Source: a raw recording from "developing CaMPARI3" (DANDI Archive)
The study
CaMPARI is a fluorescent calcium sensor that violet light converts permanently from green to red while calcium is high. It also dims reversibly on binding calcium, the opposite sign to GCaMP. To develop CaMPARI3, the authors expressed CaMPARI1 and candidate variants in mice with viral vectors and compared them by two-photon imaging of visual cortex.

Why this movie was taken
It is one of many recordings made to compare variants. Here a living P60 mouse carries CaMPARI1 variant 15, delivered by retro-orbital PHP.N virus. Imaging was at 950 nm, 100 µm deep by the recording's name, during visual stimulation (type and timing not stored). Left: fluorescence; darker means higher calcium. Right: same area, fall below each pixel's 85th percentile in this clip, in noise units (1 black, 17 white), so a calcium rise would look white. Clip 0-59.6 s, 150 frames, each averaging 12 raw frames (0.4 s); smoothed in time and space, the right panel more. It is a 172x172 px crop of a 512x512 field; crop and excerpt were placed using the authors' traces, not at random. No motion or bleaching correction; noise mottle, tissue movement, bleaching, stray light or vessel shadows can also show. Scale not recorded; no structures are labelled.

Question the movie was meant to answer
Does this variant's fluorescence change in living cortex during visual stimulation, and if so where, when and for how long?

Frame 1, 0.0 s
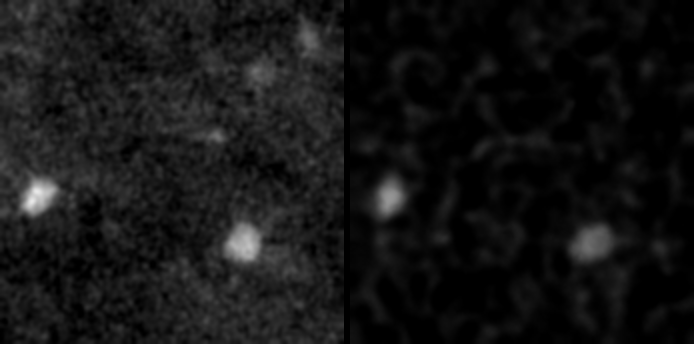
This is superficial visual cortex in a living mouse, around the layer 1/2 border if the stated depth is right, where somata sit among a dense felt of dendrites and axons. Two compact, strongly expressing cell bodies stand out, with two fainter ones that are probably partly out of focus and a short, thin process between them. They are most likely neurons, though nothing here labels cell type. The dim mottled background would be neuropil plus noise. Such sparse labelling fits either patchy viral transduction or the low cell density at this depth.

When a neuron fires, voltage-gated channels admit calcium, the sensor binds it and dims, and fluorescence recovers as pumps and buffers clear the calcium. The experiment asks whether visual drive produces such reversible dips in variant 15.

At the start, both bright somata already sit below their own upper fluorescence level, each by about 15%, while the surrounding tissue shows only faint mottle. Simple bleaching would make cells brightest at the outset, so it does not readily explain this. Both cells may therefore hold raised calcium now, but a small shift in tissue position or focus could also do it. Whether they brighten later, together or separately, will help decide.

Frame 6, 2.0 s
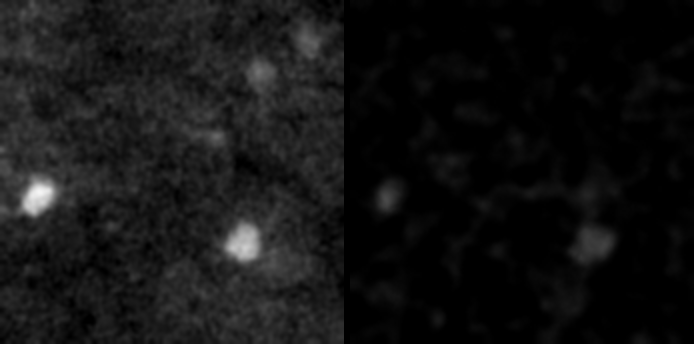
Both neurons are probably clearing calcium: over these two seconds the left soma regains about 8% of its brightness and the right about 5%, and neither has yet reached its upper level. A rise over seconds fits pumps and exchangers lowering calcium after a burst of firing, together with calcium unbinding from the sensor, though temporal smoothing prevents a true decay time from being read here. The onset came before the clip, so it cannot be tied to a stimulus.

The right neuron lags a little, but both are recovering at once, so this is only weak evidence for separate calcium histories. The surrounding neuropil brightens by only about 1%, less than an equal proportional brightening of the whole field would readily give, and shows no clear calcium response. The tissue hardly shifts sideways, although a small focus change is not excluded, because the faint somata and the thin process also change slightly in outline.

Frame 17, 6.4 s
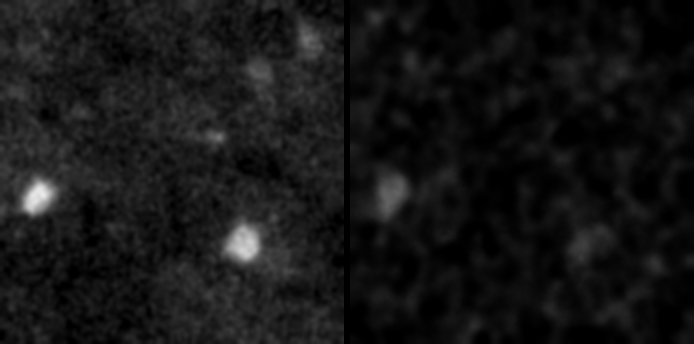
Both neurons return close to their upper fluorescence level by 2.8 s and, apart from a slight shared dip near 4.4 s, stay there until about 5.6 s, consistent with calcium back near rest and the sensor mostly calcium-free. They finish recovering together, so nothing yet requires separate calcium histories.

Between 5.6 and 6.4 s both dim again at the same moment, the left soma by about 9% and the right by about 7%, and faint dimming of about 3% appears across the surrounding neuropil. One reading is a new bout of activity: spikes admit calcium into the somata while many axons and dendrites are active together, as visual drive could cause. But a small focus shift or field-wide brightness drop would also dim everything at once, and would register most strongly in bright cells. The difference between the two somata is too small to show that the signal is cell-specific. Stimulus timing is unknown, so this onset cannot be called a visual response.

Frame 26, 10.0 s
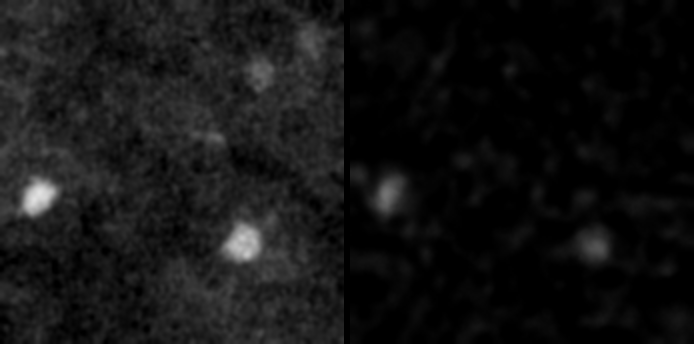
Both bright neurons probably hold raised calcium for about two seconds and then begin to clear it. The left soma falls about 16% below its earlier level by 7.2-7.6 s and the right about 14%. Both stay near that floor until about 9.2-9.6 s and only then regain fluorescence, remaining partly dimmed at 10.0 s. A plateau followed by recovery fits sustained firing that stops, after which pumps and exchangers lower calcium. A sensor slow to release calcium would also prolong it, and purified CaMPARI1 does release slowly, with a rate near 0.29 per second (PMC6202339).

The neuropil reaches its lowest point at 6.8 s, while the somata still deepen to about 7.6 s, which counts against a purely field-wide brightness drop. But the neuropil recovers only partly by 8 s, stays dim until about 9.2 s and then brightens together with the somata, so shared dimming contributes throughout. The lower of the two faint somata also dims with the neuropil. The deficits fill the bright cell bodies and the field barely shifts, arguing against sideways movement, but a focus change remains possible. The shared timing could reflect common input, with no stimulus link established.

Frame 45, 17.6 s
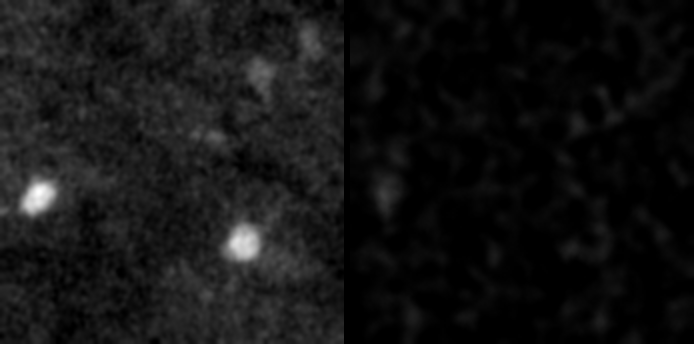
Both bright neurons finish recovering, consistent with pumps and exchangers returning calcium to near rest and the sensor releasing it. The right soma is back at its upper fluorescence level by about 11.6 s and the left by about 12.4 s. The dimming that began around 6 s therefore lasts roughly 5-6 s in both, and it reverses fully, so bleaching or photoconversion does not explain it.

From about 14 s both somata dim again, each by about 7% by 15-16 s, and both stay low through 17.6 s. The neuropil, about 2% below its brightness at 12 s, stays low as well. This shared dip comes about 8 s after the last onset and is much smaller. A modest calcium rise from low-rate firing driven by common input is possible. However, the left deficit is narrow and off-centre and the right one looks ring-like rather than filling the cell, and once shared dimming is allowed for, little remains in the right soma. A common brightness or focus change is at least as likely.

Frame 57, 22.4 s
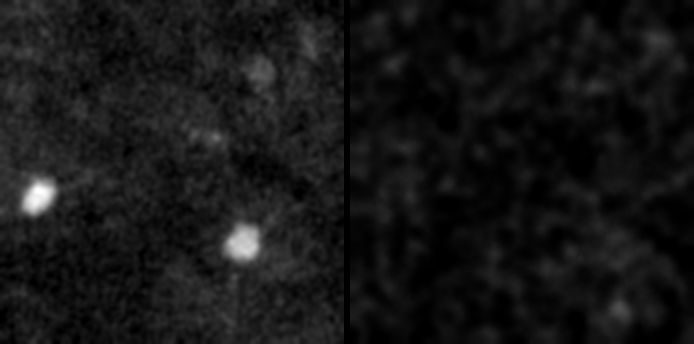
The weak dimming that began near 14 s ends in both bright neurons from about 18 s, roughly 4 s after it appeared, and everything then brightens together. By 20.0-20.8 s nearly the whole field, neuropil as well as somata, is at its brightest so far. The right soma stands about 15% above its level at 17.6 s and the left about 12%, so their earlier 'upper level' was not a full calcium-free floor, or the shared brightness has changed.

From about 21.4 s the trend reverses. By 22.4 s the neuropil has lost about 6%, the left soma about 9% and the right about 15%, and the uppermost faint soma also dims. A lull in local activity, lowering calcium in many axons and dendrites, followed by renewed firing could do this. However, such uniformity fits a common brightness or focus change at least as well. The somata change visibly too, so evenly added stray light alone is a poor fit. The fall again comes about 8 s after the previous one began. Field-wide fluctuations therefore do occur here, so the faint neuropil dimming near 6.4 s needs extra caution.

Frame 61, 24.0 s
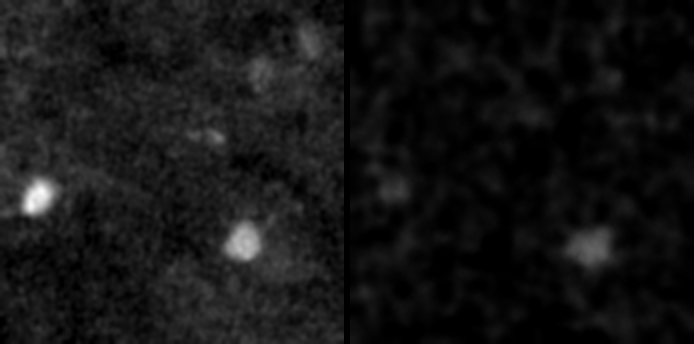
The right neuron probably adds a calcium rise of its own to the shared dimming. It keeps falling to about 23.2-23.6 s, more than 20% below its brightest level, then holds to 24.0 s, with a deficit that fills the soma. Spikes admitting calcium for the sensor to bind would do this, and the plateau suggests that entry and clearance are roughly balanced, or that the sensor is slow to recover.

At 22.8 s the deficit is diffuse and spills into nearby neuropil, but it then narrows to the cell body as the neuropil starts to brighten, so a field-wide brightness drop alone is a poor explanation. The left soma dims less, by about 12% from its peak. That is no more than the shared dimming could give, and it starts to brighten along with the neuropil. The right cell now responds clearly more than the left, unlike the nearly equal 6-10 s episode, which favours partly separate activity.

A focus change is still possible: the process below the right neuron fades and the uppermost faint soma becomes clearer. Without stimulus times, a visual response cannot be claimed.

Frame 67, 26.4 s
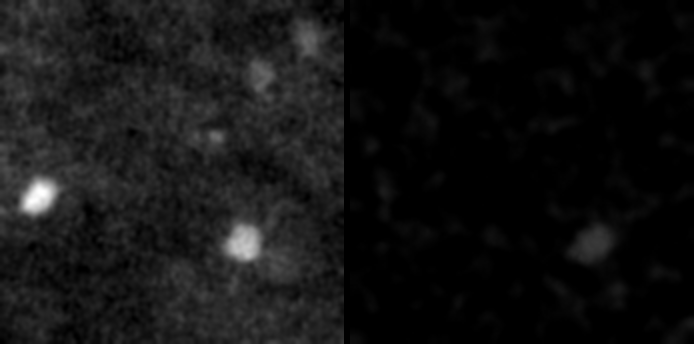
The right neuron probably still holds raised calcium and has only begun to clear it. Its deficit stays nearly level until about 25.2 s, then shrinks gradually but still fills the soma at 26.4 s, some 3.6 s after it appeared. A slow decline after a plateau fits reduced spiking, with pumps and exchangers gradually outpacing calcium entry, or slow calcium release from the sensor.

The left neuron's weak deficit narrows to one edge by 25.2-25.6 s and is nearly gone by 26.4 s as the cell brightens. A one-edged remnant suggests slight movement more than a calcium rise. Neuropil mottle also fades, so most of the field nears its upper level while the right soma stays dim. This supports a cell-specific signal, although shared brightening could account for part of its recovery. The thin process shortens and fades, so a small focus change remains possible, and no stimulus link can be made.

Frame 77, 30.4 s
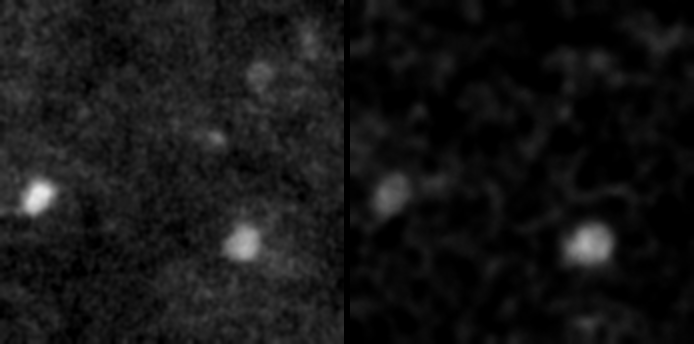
Both bright neurons probably enter a new bout of raised calcium, before the right one has fully cleared its last. The right soma's deficit shrinks to a weak, off-centre remnant by 29.2 s, but the cell is then still about 14% below its brightest level near 20.8 s, so clearance, or sensor recovery, was incomplete after more than 6 s.

From about 29.6 s both somata dim abruptly and together. By 30.4 s the right has lost about 13% and the left about 10%, and the right deficit is larger and fills the cell, which fits spikes admitting calcium faster than pumps remove it. Neuropil dims by about 3% at the same time, as at 6.4 and 22 s. The uppermost faint soma starts to dim slightly earlier, from about 28.8 s. Such recurring joint onsets, now spaced by multiples of about 8 s, could reflect shared, perhaps visual, drive, but stimulus times are missing.

A field-wide brightness drop or focus shift remains a serious alternative, because the whole field darkens. Whether the somata stay dim as the neuropil recovers will help decide.

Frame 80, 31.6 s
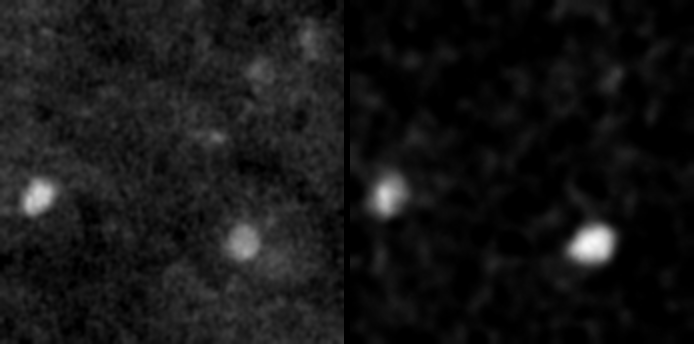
Calcium probably keeps rising in both bright neurons, most strongly in the right one, as continued spiking admits it faster than pumps and exchangers remove it. The right soma's deficit grows quickly to 31.2 s, then more slowly, filling the cell by 31.6 s, when it has lost about 20% of its brightness since 29.2 s. The left has lost about 16%, and its fall slows from about 31.2 s. Slowing in both cells suggests that entry and clearance are approaching balance, or that the sensor's response is flattening.

The neuropil stops dimming at about 30.8 s and regains only a little by 31.6 s, while both somata go on deepening. A single field-wide brightness drop cannot easily do that, so a cell-confined calcium signal becomes more likely, though the question left at 30.4 s is not fully settled until the neuropil recovers. Focus still matters, because the left deficit is strongest off-centre and the thin central process and a faint soma change outline. A faint strand of deficit above the right soma could be a dendrite, but it is barely above mottle.

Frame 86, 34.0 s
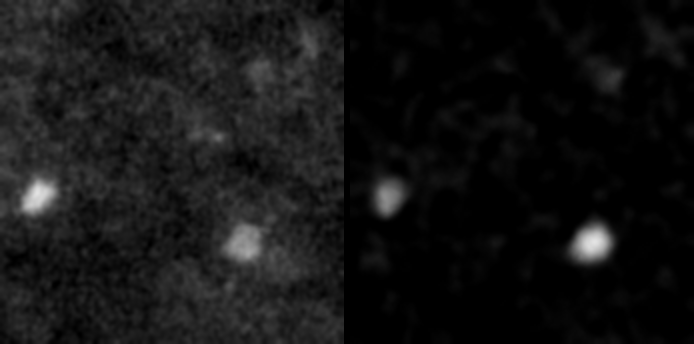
Both bright neurons probably pass their calcium peak and begin clearing it together. Both are dimmest at about 32.4 s, the right soma about 22% below its level before this episode and the left about 17%. Both then brighten steadily, and by 34.0 s each has regained roughly a quarter of its loss, which fits pumps and exchangers overtaking calcium entry as firing slows. In the deficit view the right soma seems to stay at its peak longer, but that view is saturated around 32.0-33.6 s. The right cell's larger response suggests stronger firing, although sensor amount and kinetics also shape it.

The neuropil recovers most of its own loss by 33.2 s, while both somata remain deeply dimmed. That answers the question from 30.4 s: a field-wide brightness drop cannot explain these signals, which are mainly confined to the cells. The faint strand above the right soma fades by 32.8 s, so it remains too weak to call a dendrite. Both faint somata are also dimmed, most clearly from about 32.8 s, which could be calcium or a change of focus.

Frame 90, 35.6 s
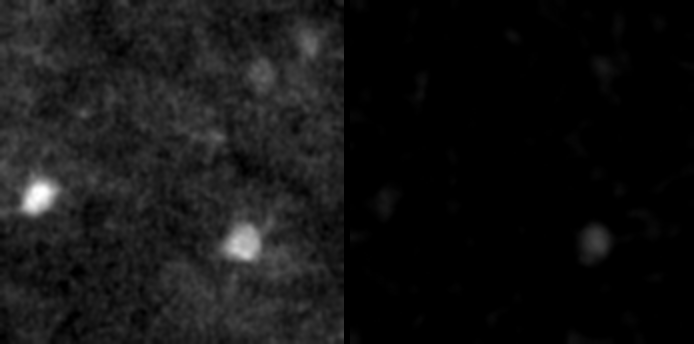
Both bright neurons are probably clearing calcium quickly now, as firing wanes and pumps and exchangers lower it enough for the sensor to release it and regain fluorescence. The left soma's deficit shrinks to a faint trace by 35.6 s. The right one roughly halves within about 0.8 s, then falls more slowly, leaving a modest deficit that still fills the cell. This slowing fits clearance that weakens as calcium nears rest, although smoothing prevents a true decay time from being read. The episode has lasted nearly 6 s, close to the earlier ones, and its reversal again argues against bleaching or photoconversion.

A small bulge of deficit on the right soma's upper side fades by 35.6 s. It could be a proximal dendrite, as a short process leaves the cell nearby, but movement could also produce it. The weak patch near a faint soma fades too, while that soma becomes clearer, so a slight focus change may contribute. Neuropil mottle falls only slightly, too little for shared brightening to explain the somatic recovery.

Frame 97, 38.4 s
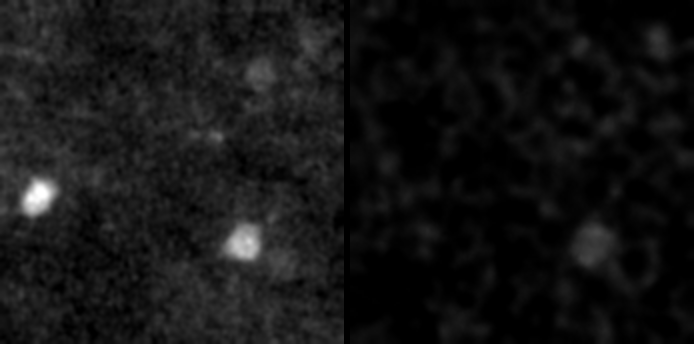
The right neuron recovers most of its fluorescence, then both bright neurons begin to dim again. The right deficit falls to a weak remnant by 36.4 s, nearly 7 s after that episode began, consistent with pumps and exchangers outlasting the firing. It then stalls there until 37.6 s while the neuropil is near its upper level, so some calcium probably remains in the cell, or the sensor has not fully released it. By 38.4 s the deficit has grown modestly and fills the soma again.

The dimming from 38.0 to 38.4 s is shared. The left soma, from a fully recovered level, loses about 4%, the right about 5%, and the neuropil about 2-3% since 37.6 s. The left barely registers as a deficit only because it started higher. As at earlier joint onsets, shared synaptic activity or a common brightness drop could underlie this, and it comes about 8 s after the last one. A focus shift also remains possible: the uppermost faint soma dims from about 36.4-36.8 s, ahead of the rest. Whether the bright somata deepen as neuropil recovers will again be the test.

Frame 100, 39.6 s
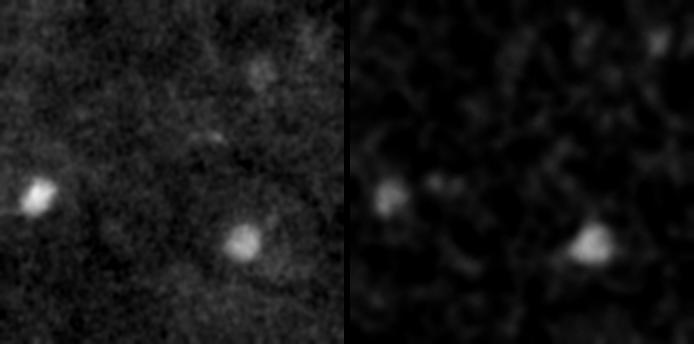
Both bright neurons enter a new calcium rise, and they do so together, as spikes probably admit calcium faster than pumps and exchangers remove it. Both fall steadily from 38.0 s and fastest at about 38.6 s. By 39.6 s each has lost about 12-13% since 37.6 s. The right soma shows the larger deficit because it had not fully recovered from the last episode.

The neuropil stops dimming at 38.8 s and brightens slightly by 39.6 s while both somata deepen. This meets the test set at 38.4 s and makes a field-wide brightness drop a poor explanation. A focus change is less easily dismissed, because the right soma looks rounder and the uppermost faint soma blurs. Two small patches beside the left neuron persist, but are too faint to call processes.

Joint onsets have now come near 6, 14 (weakly), 22, 30 and 38 s, an almost exact 8 s rhythm. Spontaneous activity would seldom be so regular, so a repeating drive such as the visual stimulus is likely. In other work with this sensor, gratings were shown for 4 s and followed by 4 or 8 s of grey (PMC9871923), the shorter of which would give this rhythm. The timing for this recording is still not known.

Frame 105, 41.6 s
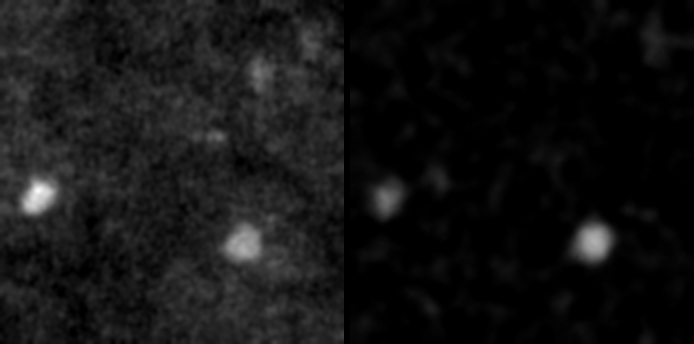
The right neuron probably holds calcium at a raised plateau, with entry from continued spiking roughly matching removal by pumps and exchangers, or with the sensor slow to recover. Its brightness stays almost level and its deficit fills the soma from 39.6 to 41.6 s. The left neuron is dimmest at about 40.0 s and then recovers only slightly, by about 2%, so it too stays mostly on a plateau.

The neuropil regains over half of its loss while the right soma stays dim, so these somatic signals remain largely cell-confined and a field-wide brightness drop is an even poorer fit.

The uppermost faint soma dims too, by about 13% from its recent best. Its deficit is strongest near 40.4 s and still about half that by 41.6 s. It is local and stands well above the mottle, so a calcium rise in this cell is possible, but its changing outline fits a focus shift as well. The patches beside the left neuron merge and fade, so they remain unassigned.

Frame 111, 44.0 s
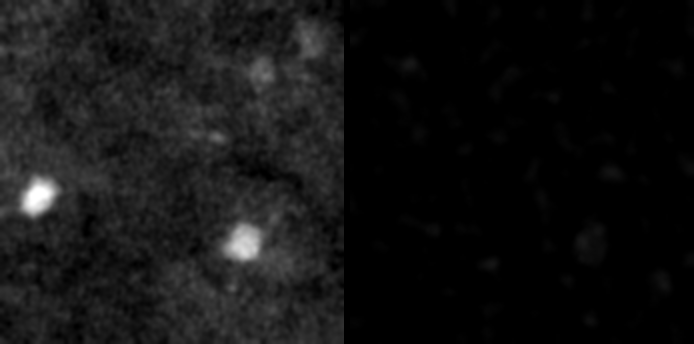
Both bright neurons probably end their calcium rise, as firing wanes and pumps and exchangers lower calcium until the sensor releases it and brightens. The right soma's plateau breaks after about 42.0 s: its deficit drops steeply to 42.8 s, then fades slowly to a trace at 44.0 s, the same fast-then-slow recovery as at 34-36 s. The left soma, with the smaller deficit, clears by about 43.2 s. The plateau ends about 4 s after this episode began, much as the 6 s one did. In all, the episode lasts roughly 5 s in the left cell and at least 6 s in the right.

Neuropil mottle almost disappears over the same steep phase, so shared brightening may exaggerate its speed, but the right cell's lingering remnant still suggests its own slower clearance.

A thin process that meets the upper side of the right soma is clear at 42.8-43.6 s and is probably its proximal dendrite. It did not dim with the soma on the plateau, so it does not report the cell's calcium above noise.

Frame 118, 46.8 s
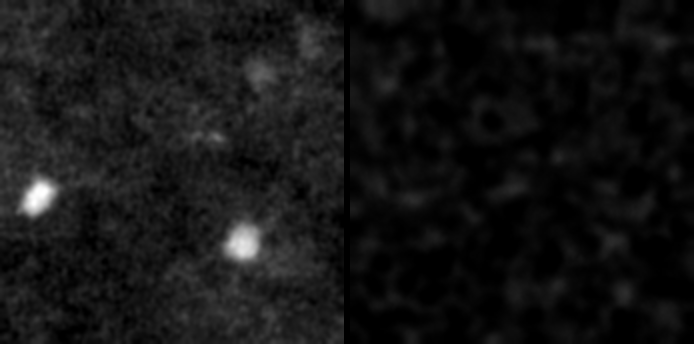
The right neuron finishes clearing calcium: its last trace of deficit is gone by 44.8 s, so the episode that began near 38 s lasted a little over 6 s there. By then both bright somata are back at or above their upper fluorescence level, with sensor probably mostly calcium-free.

From about 45.6 s the neuropil dims across the whole field, by about 4% at 46.8 s, following a mottle-free lull like the one near 20 s. Both somata dim with it, the left by about 7% and the right by about 5% from their recent best, though they started so high that little deficit shows. It comes 8 s after the 38 s onset, strengthening the case for a repeating drive. Calcium entering many axons and dendrites could explain the neuropil change. However, the somata lose no more than a proportional brightness drop would take from them, so a common brightness or focus change fits as well. The uppermost faint soma also dims. No somatic response beyond this shared dimming has followed yet.

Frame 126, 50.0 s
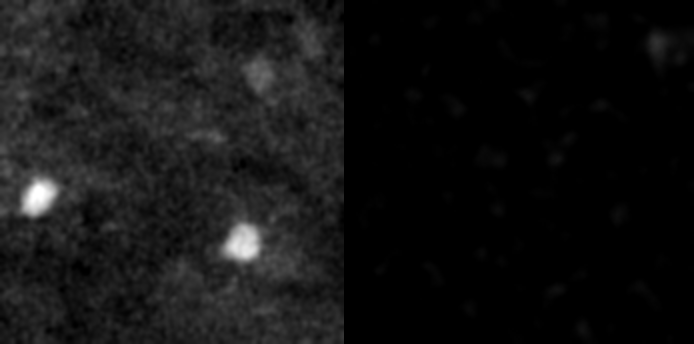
The right neuron adds nothing clear to the shared dimming of about 46 s, while the left may respond weakly. The left soma is dimmest at 47.2-47.6 s, about 9% below its level at 44.8 s, slightly after the neuropil has begun to brighten. The right loses only about 5% and stays flat. Both recover by about 50 s, with calcium probably near rest. If any calcium entered the left cell it was modest, and a common brightness or focus change explains most of the dip. If a drive does repeat about every 8 s, these cells do not answer every cycle strongly. Visual cortical neurons are often selective for stimulus orientation or direction, so a non-preferred stimulus could leave them nearly silent, but that is a guess without stimulus records.

The uppermost faint soma stays dim from 46 s, with a second low near 49.6 s and a weak deficit persisting to 50.0 s while the surrounding neuropil brightens. A small calcium rise confined to this cell is possible, but it has blurred repeatedly, so a focus change remains an alternative.

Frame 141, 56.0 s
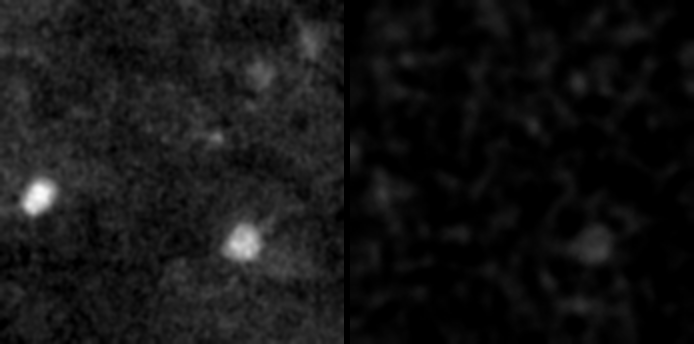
Both bright neurons rest with little calcium on the sensor through a nearly mottle-free lull around 52 s, then both dim in two steps. First, from about 53.6 to 54.8 s, the whole field dims: the neuropil and the left soma by about 3-5%, the right soma by about 7%. Then the neuropil levels off, yet from about 55.2 s both somata fall again, fastest near 55.8 s. By 56.0 s the right has lost about 14% since 53.6 s and a deficit fills it, and the left about 10% with a weaker, off-centre deficit. Somata that deepen while the neuropil is steady probably hold a new calcium rise, as spikes admitting calcium would produce.

Synaptic activity in many axons and dendrites could therefore precede somatic spiking by a second or so, though the first step could equally be a field-wide brightness or focus change, as at 46 s. The field-wide onset comes 8 s after that one, so the repeating drive gains further support, still without stimulus records. The uppermost faint soma's earlier deficit is gone by about 51.6 s.

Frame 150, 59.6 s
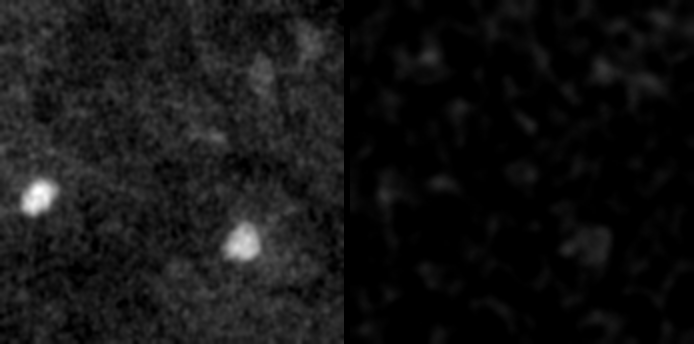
Both bright neurons reach the floor of this calcium rise near 56.8 s and then begin to clear it. From their levels at 53.6 s the right soma has lost about 17% and the left about 12%, while the neuropil has stayed almost steady since 55 s. For the right cell this deficit is about as large as the one near 24 s. Recovery starts at about 57.2 s, roughly 4 s after the field-wide dimming began, so the plateau is shorter mainly because the somata joined late. Pumps and exchangers clearing calcium, and the sensor releasing it, would then brighten the cells. By 58.4-58.8 s the right soma has regained only about half of its loss, and neuropil brightening over the same time may exaggerate the speed, so no decay time should be read from it.

The process on the right soma's upper side stays clear at 56.8-57.6 s, while the soma is most dimmed, so again it does not visibly share the calcium signal.

By 59.6 s neuropil and both bright somata dim slightly together. This falls mid-way between the 8 s onsets, where similar brief shared dips also came near 4.4 and 12.8 s, and the clip ends before a cell-specific response could be distinguished from a brightness or focus change.

